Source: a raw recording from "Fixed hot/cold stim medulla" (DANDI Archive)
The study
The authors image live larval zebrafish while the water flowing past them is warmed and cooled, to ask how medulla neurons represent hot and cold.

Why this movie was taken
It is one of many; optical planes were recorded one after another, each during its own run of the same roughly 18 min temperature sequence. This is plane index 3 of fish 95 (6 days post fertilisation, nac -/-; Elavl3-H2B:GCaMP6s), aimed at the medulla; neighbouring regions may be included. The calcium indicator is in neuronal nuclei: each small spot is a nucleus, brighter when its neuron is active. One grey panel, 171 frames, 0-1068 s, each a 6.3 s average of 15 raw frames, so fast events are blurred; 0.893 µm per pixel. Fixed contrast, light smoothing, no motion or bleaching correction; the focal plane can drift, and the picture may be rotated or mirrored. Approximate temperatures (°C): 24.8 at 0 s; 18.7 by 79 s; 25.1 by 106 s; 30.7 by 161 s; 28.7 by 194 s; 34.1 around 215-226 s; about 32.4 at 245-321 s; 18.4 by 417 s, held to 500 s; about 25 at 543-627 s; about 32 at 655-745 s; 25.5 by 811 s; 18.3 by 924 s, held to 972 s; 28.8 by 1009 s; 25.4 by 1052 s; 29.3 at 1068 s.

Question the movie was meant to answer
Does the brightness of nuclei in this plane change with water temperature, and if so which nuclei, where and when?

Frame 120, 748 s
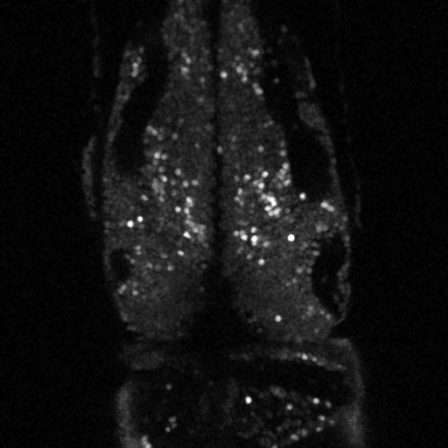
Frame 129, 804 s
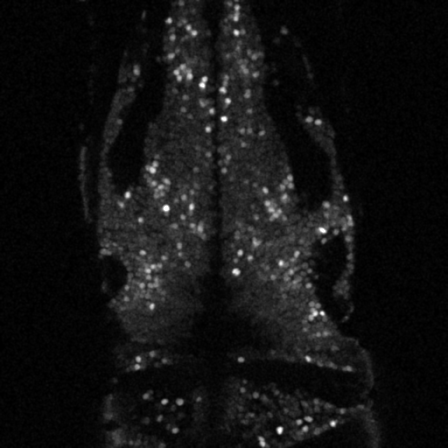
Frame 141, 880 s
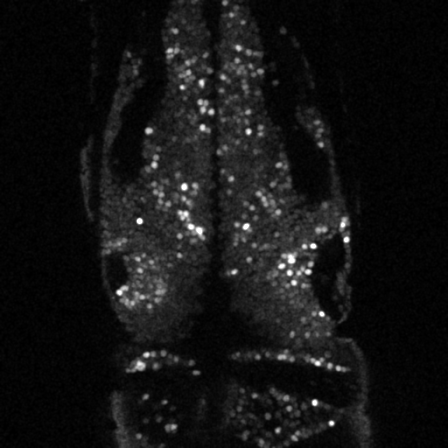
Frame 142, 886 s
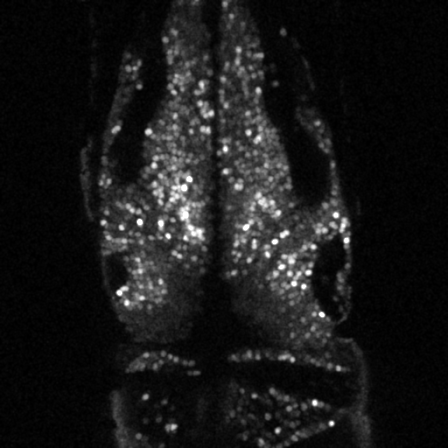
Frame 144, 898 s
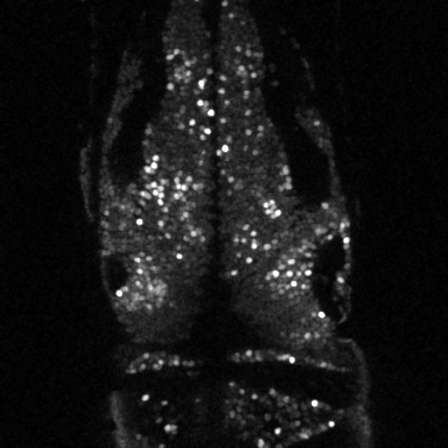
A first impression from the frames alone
A one-sided row builds up for about 50 s before the hindbrain-wide burst, then falls after it. A few nuclei in an oblique paramedian row stand out by 829-854 s near 25 °C, are much brighter at 880 s, and lie within the densest, same-side part of the 886 s burst. By 898 s most of the row is dim. Build-up, discharge and reset would fit a motor-readiness or integrator signal that triggers the burst. The notes read the row as possible cold recruitment, but it begins while the water is almost steady at 25 °C, and it is one-sided, unlike the bilateral cold clusters. Seen: the rise, burst and fall. Inference: that the row is causal or predictive. Focal drift between 854 and 880 s may contribute.

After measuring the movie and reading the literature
Hindbrain cells brighten before a burst, not reliably
Two nuclei on one side of a fish larva's hindbrain, joined late by others on both sides, really do brighten for about 38 s before one hindbrain-wide flash, but the same two brighten strongly once without a flash and do not build up before another flash, so there is no good evidence that they trigger it.

The tests that would decide this, tail or eye recording, ablation and the fast raw frames, cannot be run here, and the two that could be run came out against a trigger.

What is seen: just before one hindbrain-wide flash at 886 s, two nuclei left of the midline rise from about 1 unit at 835 s, starting at about 842 s, to the display ceiling by 873-879 s, and fall to 0.86 three frames after the burst. That is about 38 s, not 50. At 829 s only one other, restless cell of the row was bright. By the last two frames 9 of 39 left and 5 of 53 right paramedian nuclei have doubled, a left bias that is not significant (p 0.085). The plane drifts meanwhile. With the row and all bright nuclei masked out, distant frames with the most similar tissue texture show the two cells at a median of 0.84-0.94, so drift is not enough, although the match is imperfect. Averaging could smear one frame, not six; clipping hides the true peaks.

Against a trigger: of two strong episodes of these nuclei, only one ends in a burst; the other peaks at 339 s, during cooling from 32 C, and no burst follows. Of four abrupt events, two cannot be judged for depth; of the remaining two, one has the ramp and the other (766 s) does not, with the cells at baseline in the two frames before although the plane closely matches one in which they were bright. The burst's jump is nearly equal on the two sides, and the plane-wide number of rising nuclei before it is ordinary. In five other movies, 13 of 15 abrupt events had no unusual excess of rising nuclei; two in one other fish did.

Against my own reading: the row is this bright in only 10 of 171 frames, so meeting the largest burst by chance is about 6% likely, and the row collapses straight after it. A shared drive, perhaps early cooling, remains possible, though the rise begins near 24.9 C before the ramp, and the first cooling and held cold leave the cells dim.

My reading, at about 50%, is slow episodes that happened to precede a separate, mostly bilateral event. Its motor nature and the cells' identity are untested. The nearest paper, PMC8260785, already shows hindbrain neurons rising before saccades; slow lateralised hindbrain populations and their dependence on water temperature are also known (PMC4841782, PMC5608914, PMC10171858). What is new is one unrepeated 38 s rise. The source paper was not found.

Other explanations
1. Row triggers or predicts this burst: about 12%. For: order of events, collapse afterwards, low chance overlap. Against: 1 of 2 episodes without burst, 1 of 2 testable bursts without ramp, symmetric burst.
2. Shared drive, e.g. early or slight cooling or arousal, raising the row and separately favouring the burst: about 23%. For: the frame 53-58 episode falls in cooling from 32 to 27 C, and frames 139-141 meet the cooling onset at 868 s. Against: the rise starts at 842-848 s at about 24.9-24.8 C; b/c reach only 0.7-1.2 in the first cooling (frames 7-12), stay low in held cold (0.5-1.4, frames 146-158), and do not clearly rise in the 745-811 s cooling, where depth is only partly matched.
3. Focal drift as main cause: about 10%. For: drift is monotonic through frames 134-141 (r 0.83 to 0.50), and depth moves in the frame 50-58 episode too. Against: masked-texture matches are 3-4 times dimmer.
4. Left/right alternating turning circuit, a specific form of the best explanation, not separable here. For: left mean rises 0.70 to 0.98 while right falls 0.98 to 0.70 in frames 48-58. Against: depth changes there, median correlations with the row are near zero on both sides (-0.21 to 0.00), rhombomeres are unmapped.
Remaining 5%: none of these.

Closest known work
Nearest: PMC8260785 (opened, passages read): hindbrain nuclei rise seconds before spontaneous saccades, direction-selective, clustered in dorsal rhombomeres 2-3; ablation delays saccades. Same: build-up before an event, nuclear sensor. Differs: many events with eye tracking, seconds rather than 38 s, no thermal stimulus. Left as new here: only a single 38 s rise before a bilateral burst during thermal flow, not shown to be predictive.
PMC4841782 (opened, passages read): ARTR, slow lateralised activity in rhombomeres 2-3 biasing turns. Same: slow, lateralised hindbrain groups. Differs: tuned to turns, no long ramp to a bilateral burst.
PMC10171858 (opened, passages read): ARTR persistence depends on water temperature, 18-33 C. Differs: steady temperatures, light-sheet.
PMC5608914 (opened, passages read): self-oscillating left/right hindbrain population pacing saccades and orienting bouts.
PMC12151342 (opened, passages read): thermal stimuli, mixed-selectivity neurons and swim initiation, same Elavl3-H2B:GCaMP6s line; no such row in the passages read.
PMC12803470 (not opened, abstract only): hidden Markov models of ARTR.

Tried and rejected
Trigger or readiness: not supported (1 of 2 episodes, 1 of 2 testable bursts). Frames 27 and 34 as tests: discarded, wrong depth (similarity to frames 137 and 141 below 0.5). Focus only: insufficient. Plain cold cell: insufficient. Burst strongly left-sided: not borne out in jump size. Strict one-sidedness: not borne out (correlated nuclei 6/39 left, 4/53 right, p 0.31).
Averaging and display: 6.3 s averaging can smear an event by about one frame, so it could not make a 6-frame rise, but it hides event onset within frame 142 and could hide short ramps before frame 123. The fixed contrast clips b and c at frames 55 and 138-142. Single-plane imaging means cells can leave the plane; the contact sheet first read skipped frames 138-140, though not so as to create the rise.
Technical: whole-frame registration failed at some frames, replaced by bounded per-side shifts; annulus ratios were inflated and used only for ranking; one script failed.

